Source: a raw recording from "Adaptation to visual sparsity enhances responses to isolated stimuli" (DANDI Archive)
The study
The authors use two-photon imaging of genetically targeted neurons in the optic lobe of living, head-fixed Drosophila viewing light and dark patterns. They ask how ON (brightening) and OFF (darkening) motion pathways adapt to stimulus sparsity, that is, whether contrast changes are rare and isolated or dense.

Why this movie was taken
It is one of many recordings across cell types and flies, collected to compare responses to such stimuli; it was not chosen for what it shows and may be uneventful. Tm1 neurons (OFF-pathway medulla cells) express GCaMP6f (brighter = more calcium) in a female, 2-7 days old (w_+;R41G07AD_UASGC6f;R74G01DBD_+). Top: fluorescence, background-subtracted. Bottom: change from each pixel's clip median (grey none, white brighter, black dimmer). One optical plane; 195 frames, each averaging 4 raw frames, about 0.31 s apart, covering 0-59.69 s, from 2.4 min into a 15 min recording. Times assume 13 frames/s; the file also carries a conflicting rate of 3. Stimulus identity and timing are not recorded; scale is unknown. Both panels are smoothed; speckle is photon noise, paired black and white edges may be motion, and faint stripes stray stimulus light. The picture may be rotated or mirrored.

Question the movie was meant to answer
Does Tm1 calcium change during visual stimulation, and if so where, when and in which direction?

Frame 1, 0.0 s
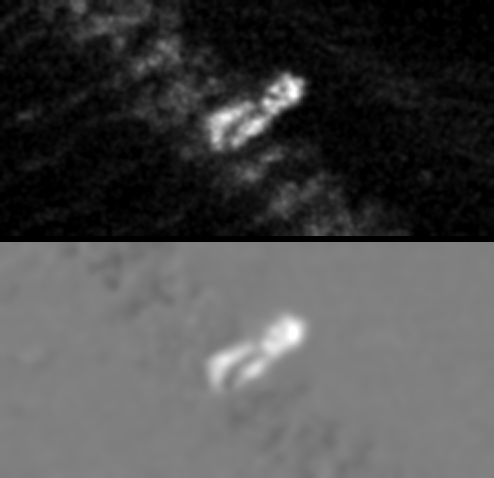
Tm1 neurons repeat once per column, each sampling a small patch of visual space. In other work, L2 lamina cells drive Tm1 in the medulla when light dims, and Tm1 releases acetylcholine onto T5 dendrites in the first lobula layer, feeding OFF motion detection. Calcium enters a depolarised Tm1 through voltage-gated channels, so GCaMP6f reports its excitation, with a decay of a few hundred milliseconds. The experiment asks whether that response depends on how rare or crowded contrast changes are.

Here the Tm1 arbors form a dim, patchy band, and one small group within it is strongly active. Two bright processes run side by side across the band and lead to a compact bright tuft at one end, an arrangement expected of columnar terminals or branches; this is probably one column or two neighbours. Whether the layer is lobula or medulla cannot be told from this plane. The active group lies far above its own clip median, so this is raised calcium rather than simply high expression. Other arbors sit at or slightly below theirs, so excitation is confined to a few columns, perhaps by a local darkening. It began before the clip, so its onset is unseen.

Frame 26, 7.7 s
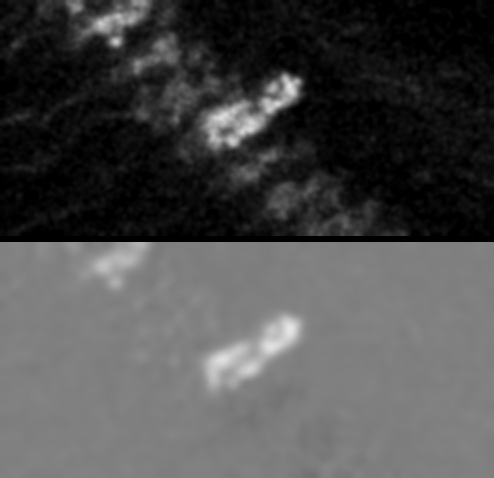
The active Tm1 column keeps its calcium high throughout this interval, with brief dips, while other columns give short, weaker pulses. GCaMP6f decays within a few hundred milliseconds, so the plateau means calcium is still entering rather than lingering on the sensor. In other work Tm1 responds fairly transiently to darkening, so one brief dimming would not explain it; repeated drive or depolarisation arising within the cell is more likely, and an unhealthy cell is possible.

The end tuft loses a quarter to nearly half of its excess near 2.2, 4.3, 6.2 and 7.4 s and regains most of it within about a second after the earlier dips. At 2.2, 4.3 and 6.2 s, arbors on both sides and some fine neurites brighten for a frame or two as the tuft dips. A stimulus update with opposite effects, or inhibition between columns, could produce this; a brief focal shift is also possible. At 7.4 s the distant group at the band's far end more than doubles its signal and is already falling by 7.7 s, while the arbors in between stay near baseline. That is a local calcium rise, probably a separate OFF input, not activity spreading from column to column.

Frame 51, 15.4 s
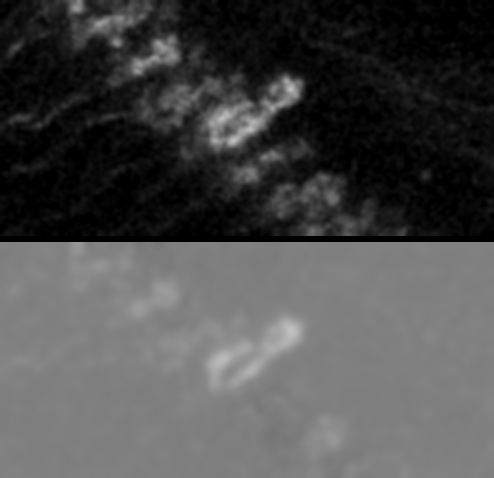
The dominant Tm1 column recovers, then loses nearly all its calcium by 15.1 s and begins to rebuild it, while most of the band fires as it falls. It is back at full strength by 8.0 s and stays high, with brief dips, until about 13.2 s. From 13.5 s its tuft drops from almost four times its clip median to about 1.4 times at 15.1 s, then climbs again at 15.4 s. A cell with steadily failing calcium control becomes less likely, since it can still clear calcium within two seconds.

The distant group is back to baseline by 8.6 s, a brief rise consistent with a transient OFF response. The column beside the dominant one and its neurite rise from 13.8 s, and by 14.5 s columns on both sides are active together; the far group follows at 14.8 s and a column between at 15.1 s. Several are already weakening by 15.4 s. This near-shared timing suggests a common cause more than unrelated local inputs.

Other arbors sit lowest while the dominant column peaks and rise as it falls, including in its brief dips. Surround inhibition or a changed stimulus could explain this, though a small focal shift may contribute.

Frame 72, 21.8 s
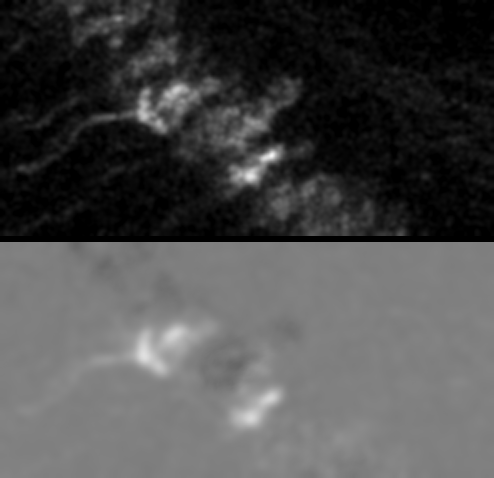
The dominant Tm1 column rebuilds its calcium and then falls quiet, while the columns on either side of it become active. It peaks around 16.6 s, stays high through 18.5 s, fades by 19.7 s, and by 21.8 s lies slightly below its clip median. Such complete clearance further weakens the unhealthy-cell idea; repeated or prolonged drive that has now stopped fits better. During its plateau, the far group at one end of the band rises briefly, followed by another group at 19.7 s.

Both flanking columns start rising by 20.9 s and are strong at 21.8 s. The arbors keep their positions, so a focal shift is unlikely to explain this. Darkening may have moved to neighbouring patches of visual space, or the flanks may have been freed from surround inhibition; without stimulus timing, neither can be confirmed. In one flank, calcium also rises along a single neurite joining the arbor, which suggests depolarisation of an individual Tm1 cell extending beyond its branches. Whether that neurite is an axon or a cell-body fibre is unclear.

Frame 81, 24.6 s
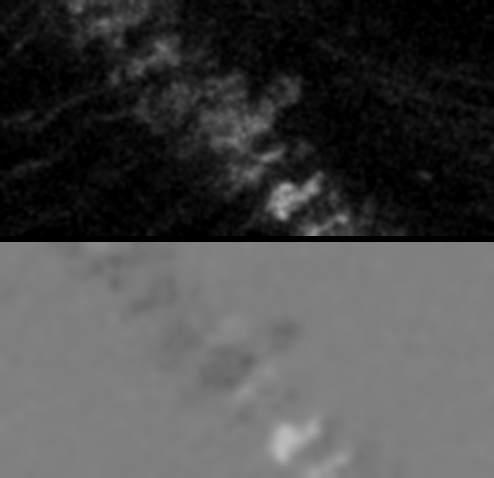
The two flanking Tm1 columns keep the same timing but differ in strength, which fits a shared stimulus acting unequally on two patches. Both dip at 22.2-22.5 s and both rise again at 22.8 s. In the flank with the active neurite this second rise is small, and arbor and neurite fade by 23.4-24 s, as expected if they belong to one cell. The compact flank rebounds to a stronger peak, about three times its clip median at 22.8 s, with its own neurite brightening too, and stays high to 23.4 s before clearing to near baseline by 24.3 s. Its outer tip stays at baseline throughout, so this calcium is confined to the inner arbor. This looks like a second depolarisation followed by calcium removal at roughly GCaMP6f's decay speed.

The dominant column stays quiet apart from a slight rise at 23.4 s. Because both flanks switch off without it recovering, simple release from its inhibition now explains them less well than brief OFF inputs.

Farther along, the band's end rises intermittently from about 22.8 s, while a column nearer the compact flank fires abruptly only at 24.6 s. That order argues against continuous spread from neighbour to neighbour.

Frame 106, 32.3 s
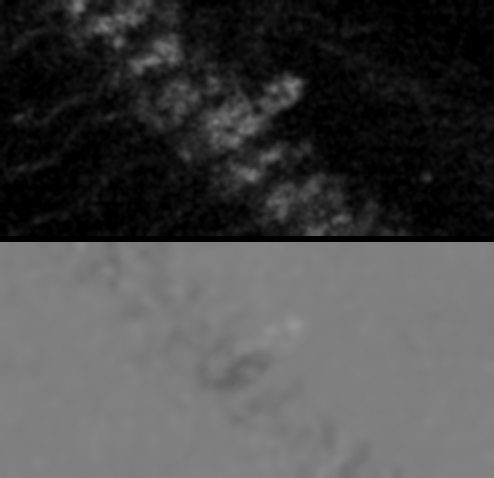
The Tm1 population shifts from sustained calcium to brief pulses in scattered columns, so OFF drive in this plane is probably sparser now, or the cells have adapted; without stimulus timing these cannot be separated. The column active at 24.6 s has cleared by 25.2 s, consistent with transient input and calcium removal. The compact flank fires once more at 26.5 s, more than doubling its signal for about a second, again without its outer tip.

At 27.1 s, another column brightens weakly together with a long neurite that joins it, and both fade by 28.3 s. That supports depolarisation of a whole Tm1 cell rather than a local branch event. The same arbor rises more at 30.8 s, just after the column with the other neurite at 30.2-30.5 s.

The strongest single response of the later seconds is at the band's far end, which doubles at 29.2-29.5 s together with the compact flank's outer tip, while the flank's arbor stays at baseline. Tip and arbor can therefore respond independently, and probably belong to different cells.

The central tuft gives small, brief rises near 28.3 and 32.0 s between low stretches, while the arbor beside it stays mostly at or below median.

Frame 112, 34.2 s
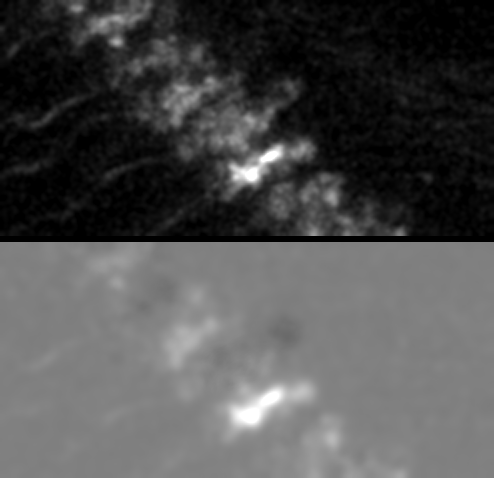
One Tm1 column beside the central one fires a strong calcium rise, so the lull noted at 32.3 s was not a lasting loss of responsiveness. A weak rise touches columns on both sides of the centre for one frame at 32.9 s and is gone by 33.2 s. The arbor beside the centre is then near baseline at 33.5 s, clearly raised at 33.8 s and more than three times its median by 34.2 s, with its outer tip rising as steeply and its neurite visible. A rise this fast fits fresh depolarisation opening calcium channels, probably from a local OFF input, rather than slow build-up. Since the arbor has fired without the tip before, this is more likely two neighbouring cells driven together than one terminal filling.

Other columns respond separately: one near the band's opposite end rises first at 33.5 s and is fading by 34.2 s, while a column on the central one's other side grows at 33.8-34.2 s. Another neurite also brightens briefly at 33.8 s, though its parent arbor is unclear.

The central column does not join in, and its tuft falls from slightly above median at 33.5 s to below it as the others rise. Surround inhibition could cause that, but so could lost drive or a small focal shift.

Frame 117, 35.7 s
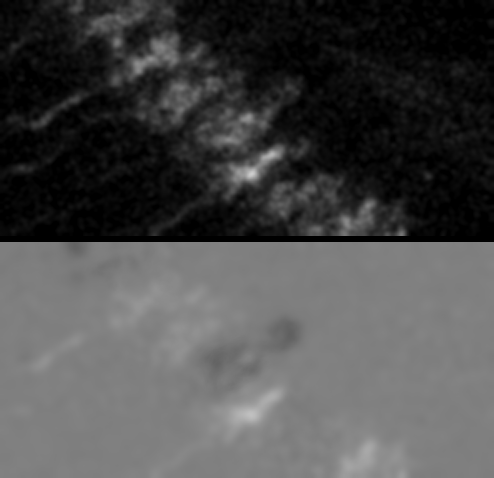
The strongly active Tm1 column clears most of its calcium within about a second, which makes this a brief event unlike the central column's earlier plateaus. Its arbor falls steadily from 34.2 to 35.1 s, close to GCaMP6f's decay speed, so calcium entry probably stopped soon after the peak. The neurite joining it rises together with the arbor at 34.2 s and stays raised to 35.4 s while the arbor loses three quarters of its excess. Calcium probably clears more slowly there, although a slight plane shift could also contribute.

At 35.4 s the arbor rebounds while its outer tip stays near baseline, as expected if the tip belongs to another cell. A column toward one end of the band and another at the opposite end, both active earlier in this interval, rise again in that same frame, then weaken by 35.7 s. Columns between them do not brighten, so a common stimulus update darkening several separate patches is plausible, though unproven.

The central column's tuft sinks to less than half its median by 35.1 s and stays there, even as its neighbour declines, which weakens inhibition from that neighbour as the explanation.

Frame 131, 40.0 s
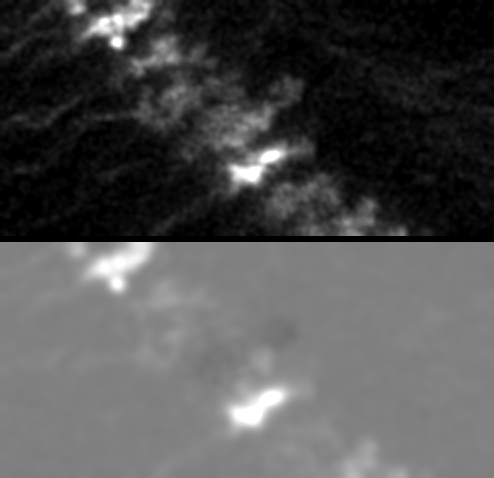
Nearly the whole Tm1 band fires in one frame at 40.0 s, after several seconds of weak, scattered activity, and two widely separated columns lead it. Between 39.7 and 40.0 s, the column that peaked at 34.2 s and another near the band's opposite end go from close to baseline to about three times their medians or more. Columns at both extremes roughly double, and most of those between rise by a fifth to a half. Onset within 0.3 s across that distance argues against spread from neighbour to neighbour and strengthens the idea of a shared stimulus update. The central tuft is the exception, dipping slightly below its median.

In the first column the arbor is brilliant and its neurite rises with it, so calcium enters arbor and neurite at about the same time.

Before this, the first column rebounds once at 36.0 s and decays, small rises appear in different columns from 36.3 to 37.8 s, and by 38.5 s the band is nearly quiet. The central tuft is still at its low level then, so active neighbours need not be holding it there; earlier plateaus raised its median, so this low level may simply be rest. At 39.1 s it rises to about median while the band is quiet.

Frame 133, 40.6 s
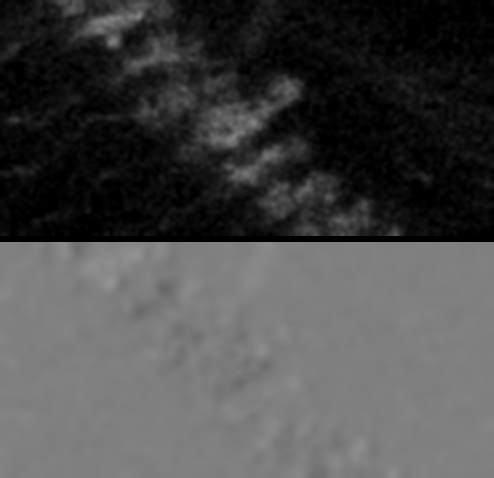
Both active Tm1 columns shut down together, clearing nearly all their calcium in about 0.6 s, so the paired response was a brief pulse. The column beside the central one loses most of its signal by 40.3 s and is near its median by 40.6 s. The distant column falls more slowly and keeps a slight excess, perhaps from a larger load or slightly longer calcium entry. Decay this fast, if the assumed time base is right, suggests that entry had stopped by about 40.0 s. The weaker rises elsewhere end with them, and shared onset and near-shared ending fit a common stimulus update better than chance, though it remains unproven.

The first column's neurite fades to baseline over the same two frames, so arbor and neurite behave as one cell here.

The central tuft rises modestly above its median at 40.3 s as the others clear, then returns to it at 40.6 s. It had already reached median before the pulse, so release from the neighbour cannot explain the whole recovery. The brief dip at 40.0 s remains consistent with surround inhibition or with a stimulus update acting oppositely on its patch.

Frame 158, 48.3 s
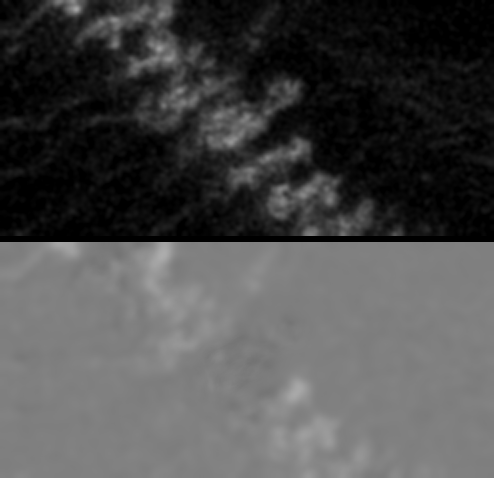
The central Tm1 tuft stays at a low, nearly flat level for about seven seconds, 40.9 to 48.0 s, while other columns fire in turn. The level holds from 41.8 to 46.8 s whether its neighbours are active or, as at 44.3 s, almost quiet, so inhibition from active neighbours in this plane does not readily explain it. It probably marks rest, or near rest, beneath a median raised by the early plateaus. In other work Tm1 did not respond to bright bars (PMC8371135), so light pulling it below rest is less likely.

The neighbour's outer tip fires first, reaching about four times its median at 40.9 s with a smaller rise in its arbor. A column on the opposite side pulses at 41.5 and again at 44.0 s, each time for about a second or less. From 45.2 s the band grows busier: at 45.8 s a cell at the far end fires intensely, filling its terminal and neurite together, as expected of whole-cell depolarisation, while the neighbour's outer neighbour nearly triples. At 47.4-48.0 s columns along most of the band rise together, strongest in the neighbour's outer tip.

By 48.3 s these have weakened to modest rises, and the central tuft is back near its median.

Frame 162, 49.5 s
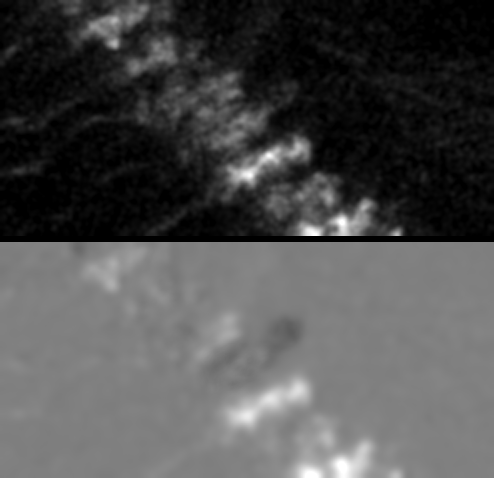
The rises that had weakened by 48.3 s give way to strong calcium pulses in separate Tm1 columns, probably because new local OFF inputs arrived. One column near an end of the band fires first, at 48.6-48.9 s, then loses part of its calcium. The column beside the central one begins to rise at 48.9 s and is active along its whole length by 49.2-49.5 s, with a faint neurite joining it. Its outer tip reaches more than four times its median and its arbor about two and a half times; because tip and arbor have each fired without the other before, this is probably two cells active together rather than one filling completely. Columns at the opposite end are already bright at 48.9 s, dip and brighten again at 49.5 s, which suggests repeated calcium entry. The column between these two active groups is only modestly raised, again arguing against spread.

The central tuft drops back to its low level from 48.9 s, just as its neighbour rises, while its arbor recovers partly at 49.2 s. Surround inhibition remains possible, but the tuft may simply have lost its own drive as the neighbour's patch darkened. The tuft and that part of the arbor may belong to different cells, or a small focal shift may contribute.

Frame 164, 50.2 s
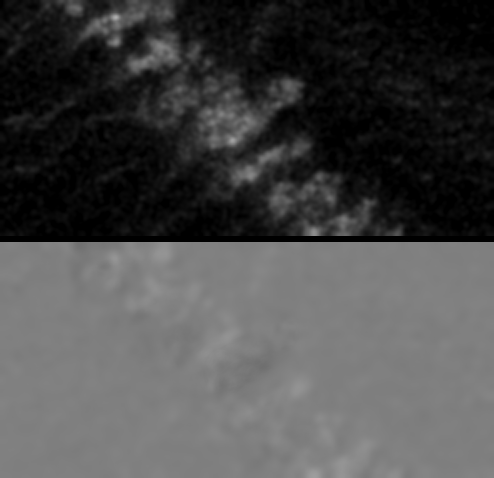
The active Tm1 columns clear their calcium together as the central column rises, so activity across the band returns close to its median. The column beside the central one and the group at the near end of the band both weaken by 49.8 s and keep only a slight excess by 50.2 s. Calcium entry probably stopped in both at about 49.5 s, and the faint neurite joining the first column is back at baseline with its arbor by 50.2 s. Columns near the opposite end are modestly raised at 49.8 s and weaken too, so not every cell follows the same course.

The central tuft is still at its low level at 49.8 s, then more than doubles to reach its clip median by 50.2 s, with the nearer process of its arbor rising slightly. Because that median was raised by the early plateaus, this is probably a small calcium rise from rest rather than recovery from suppression. A fall in the other columns with a rise in this one fits a shared stimulus update, in which darkening leaves some patches and reaches the central one, better than a uniform dimming or focal loss. Release from surround inhibition could produce the same pairing.

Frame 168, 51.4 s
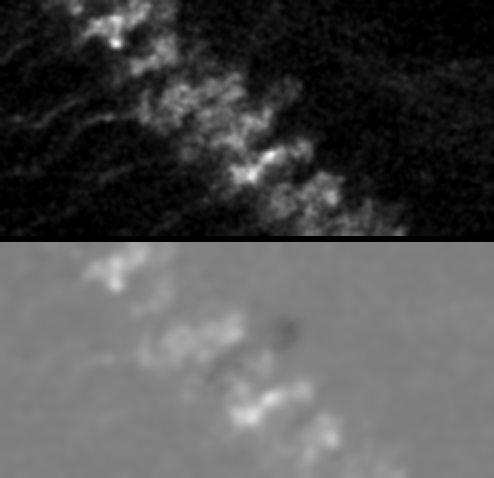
The Tm1 population goes from near rest to a rapid series of local calcium pulses, probably because new OFF inputs reach several patches of visual space in quick succession. After a quiet moment at 50.5 s, the column beside the central one fires at 50.8 s, together with one toward the far end and, more weakly, one beyond the neighbour. The neighbour's arbor holds its calcium at 51.1 s and climbs further at 51.4 s, its outer tip rising in step, which suggests continued calcium entry.

The central arbor's edge facing that column doubles at 51.1 s, its core brightening with it, and most of this fades by 51.4 s, while the central tuft stays below median. The strip and tuft therefore probably belong to different cells, or to separate calcium compartments, so a second cell may overlap the central one in this column. A slight focal shift could exaggerate the split.

On the central column's other side, arbors and an attached neurite rise from 51.1 s, and by 51.4 s nearly the whole band is active, including the group at its far end. The drop is confined to the central tuft, so this is not general suppression beside an active neighbour.

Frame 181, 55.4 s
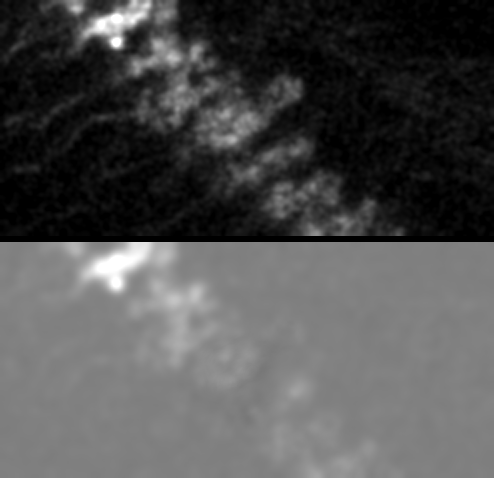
Two Tm1 columns on one side of the central one hold their calcium high for about two seconds within a period when most of the band is active, so OFF drive was probably sustained or repeated rather than a single brief pulse. The column beside the centre is at about two to three and a half times its median from 51.7 to 53.8 s, with a raised neurite. Its outer neighbour rises even more steeply, to about four times its median at 52.3 s. Both drop at 53.2 s and fire again at 53.5-53.8 s, as expected of a shared, renewed input. They fall from 54.2 s and the nearer arbor is almost at median by 54.8 s. Its outer tip follows its own course, fading by 53.2 s while the arbor is still bright, consistent with another cell.

On the centre's other side a column peaks at 52.9-53.2 s. The central tuft stays low throughout except for a partial rise at 53.2 s, exactly when those two columns dip, and it returns to about median at 54.8 s as they clear. This pairing therefore involves more than one column; surround inhibition or opposite changes of drive on their patches would both explain it.

The far-end group pulses separately, rising at 54.2 s, dipping at 54.5-54.8 s and peaking at 55.1-55.4 s, probably from renewed local input.

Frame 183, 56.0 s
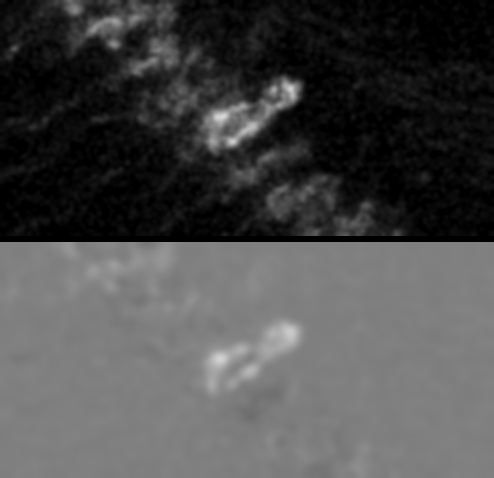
The central Tm1 column regains raised calcium after a long, mostly quiet stretch, probably because its patch of visual space has darkened again. Its two side-by-side processes and end tuft rise together at 55.7 s and more by 56.0 s, to about twice the tuft's median and roughly half its level at the start, while the core between the processes stays near median. This matches the pattern at the start of the clip, so the column has kept its ability to respond. The shared rise of processes and tuft favours one cell, while the flare of the inner strip and core without the tuft at 51.1 s points to a second cell overlapping it.

The far-end group clears most of its calcium over the same 0.6 s, and the weaker columns in between fade too. The neighbours that fired while the centre was low are now back at their resting level, reversing the earlier pairing. Surround inhibition or opposite changes of drive would explain this; a slight focal shift could hardly account for the central rise.

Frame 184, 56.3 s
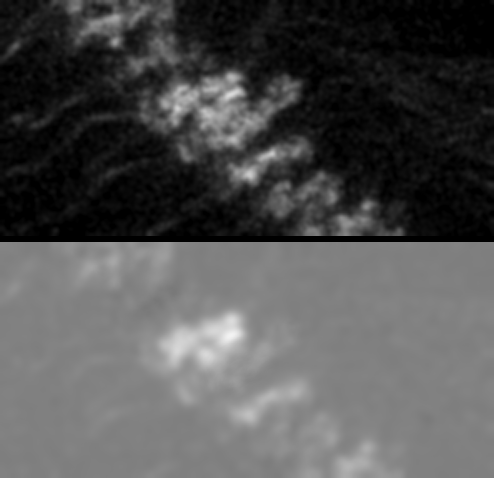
The central Tm1 column's renewed response is brief, and columns on both sides fire as it fades, probably because darkening has reached their patches of visual space. Its end tuft falls from twice its median to only slightly above it within one frame, at the fast end of GCaMP6f's decay, so calcium entry probably stopped at about 56.0 s; the outer process falls less. On one side, a broad group spanning perhaps two columns goes from near rest to the strongest relative rise in the band, up to nearly four times its median. On the other, the neighbour rises along its whole length, outer tip more than arbor, and columns beyond it rise too. Nearly every column takes part, so the reciprocal relation is between the centre and most of the band, not one neighbour.

The simultaneous onset on both sides fits a shared stimulus update better than spread. Several fine neurites also become visible and the central core fills in, suggesting wider depolarisation. A small focal shift could explain part of that and exaggerate the tuft's loss, but hardly the strong flank response.

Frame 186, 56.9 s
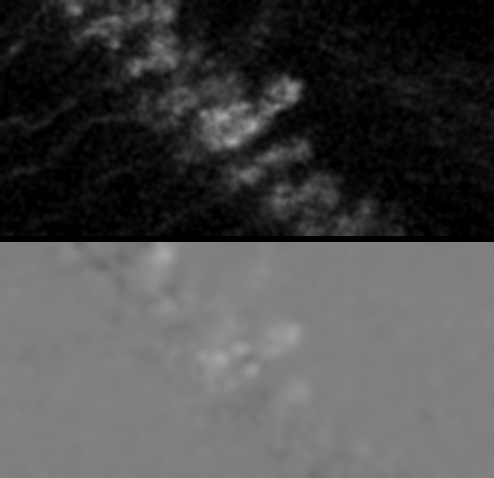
The Tm1 response moves to new columns and then collapses across most of the band, so the burst at 56.3 s was probably a set of brief OFF inputs. The broad flank loses about half its excess calcium by 56.6 s and is near median by 56.9 s, close to GCaMP6f's decay speed, so calcium entry probably stopped soon after its peak. As it falls, the next group outward fires at 56.6 s and largely clears. On the other side, the column beyond the neighbour also peaks then, although a farther column was already active at 56.3 s, so this is not a simple outward wave.

In the neighbour, calcium fades first at the inner end while the outer tip peaks at 56.6 s, suggesting separate compartments or overlapping cells.

By 56.9 s the central tuft and arbor rise modestly together as both flanks quieten. This again fits reciprocal pairing, through release from surround inhibition or renewed darkening of the central patch.

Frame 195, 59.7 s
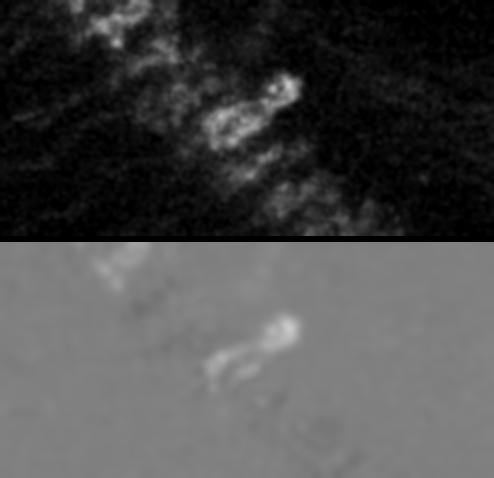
The Tm1 band gives one more shared pulse, then the central column ends the clip building calcium again, probably because its patch of visual space has darkened, possibly repeatedly. At 57.5 s columns on both sides of the centre rise together for about one frame, some to about twice their medians, with a faint neurite brightening, while the central tuft drops below its median. By 57.8 s most have nearly cleared. Such a brief, band-wide onset again fits a common stimulus update better than spread.

The band is almost quiet at 58.5 s, apart from the neighbour's outer tip. The central tuft then climbs steadily from about 58.5 s to roughly twice its median by 59.7 s, with its two processes rising less, while the core between them stays near median. This rise takes more than a second, slower than the abrupt flank pulses, so calcium entry is probably sustained or repeated. The neighbours were only weakly active just beforehand, so release from their inhibition alone explains this rise poorly; direct OFF drive fits better.

A group at the band's far end rises modestly from 58.8 s while the columns between stay quiet, again arguing against spread. The sharper central outline suggests a small focal shift may add to the signal. The response's end is unseen.

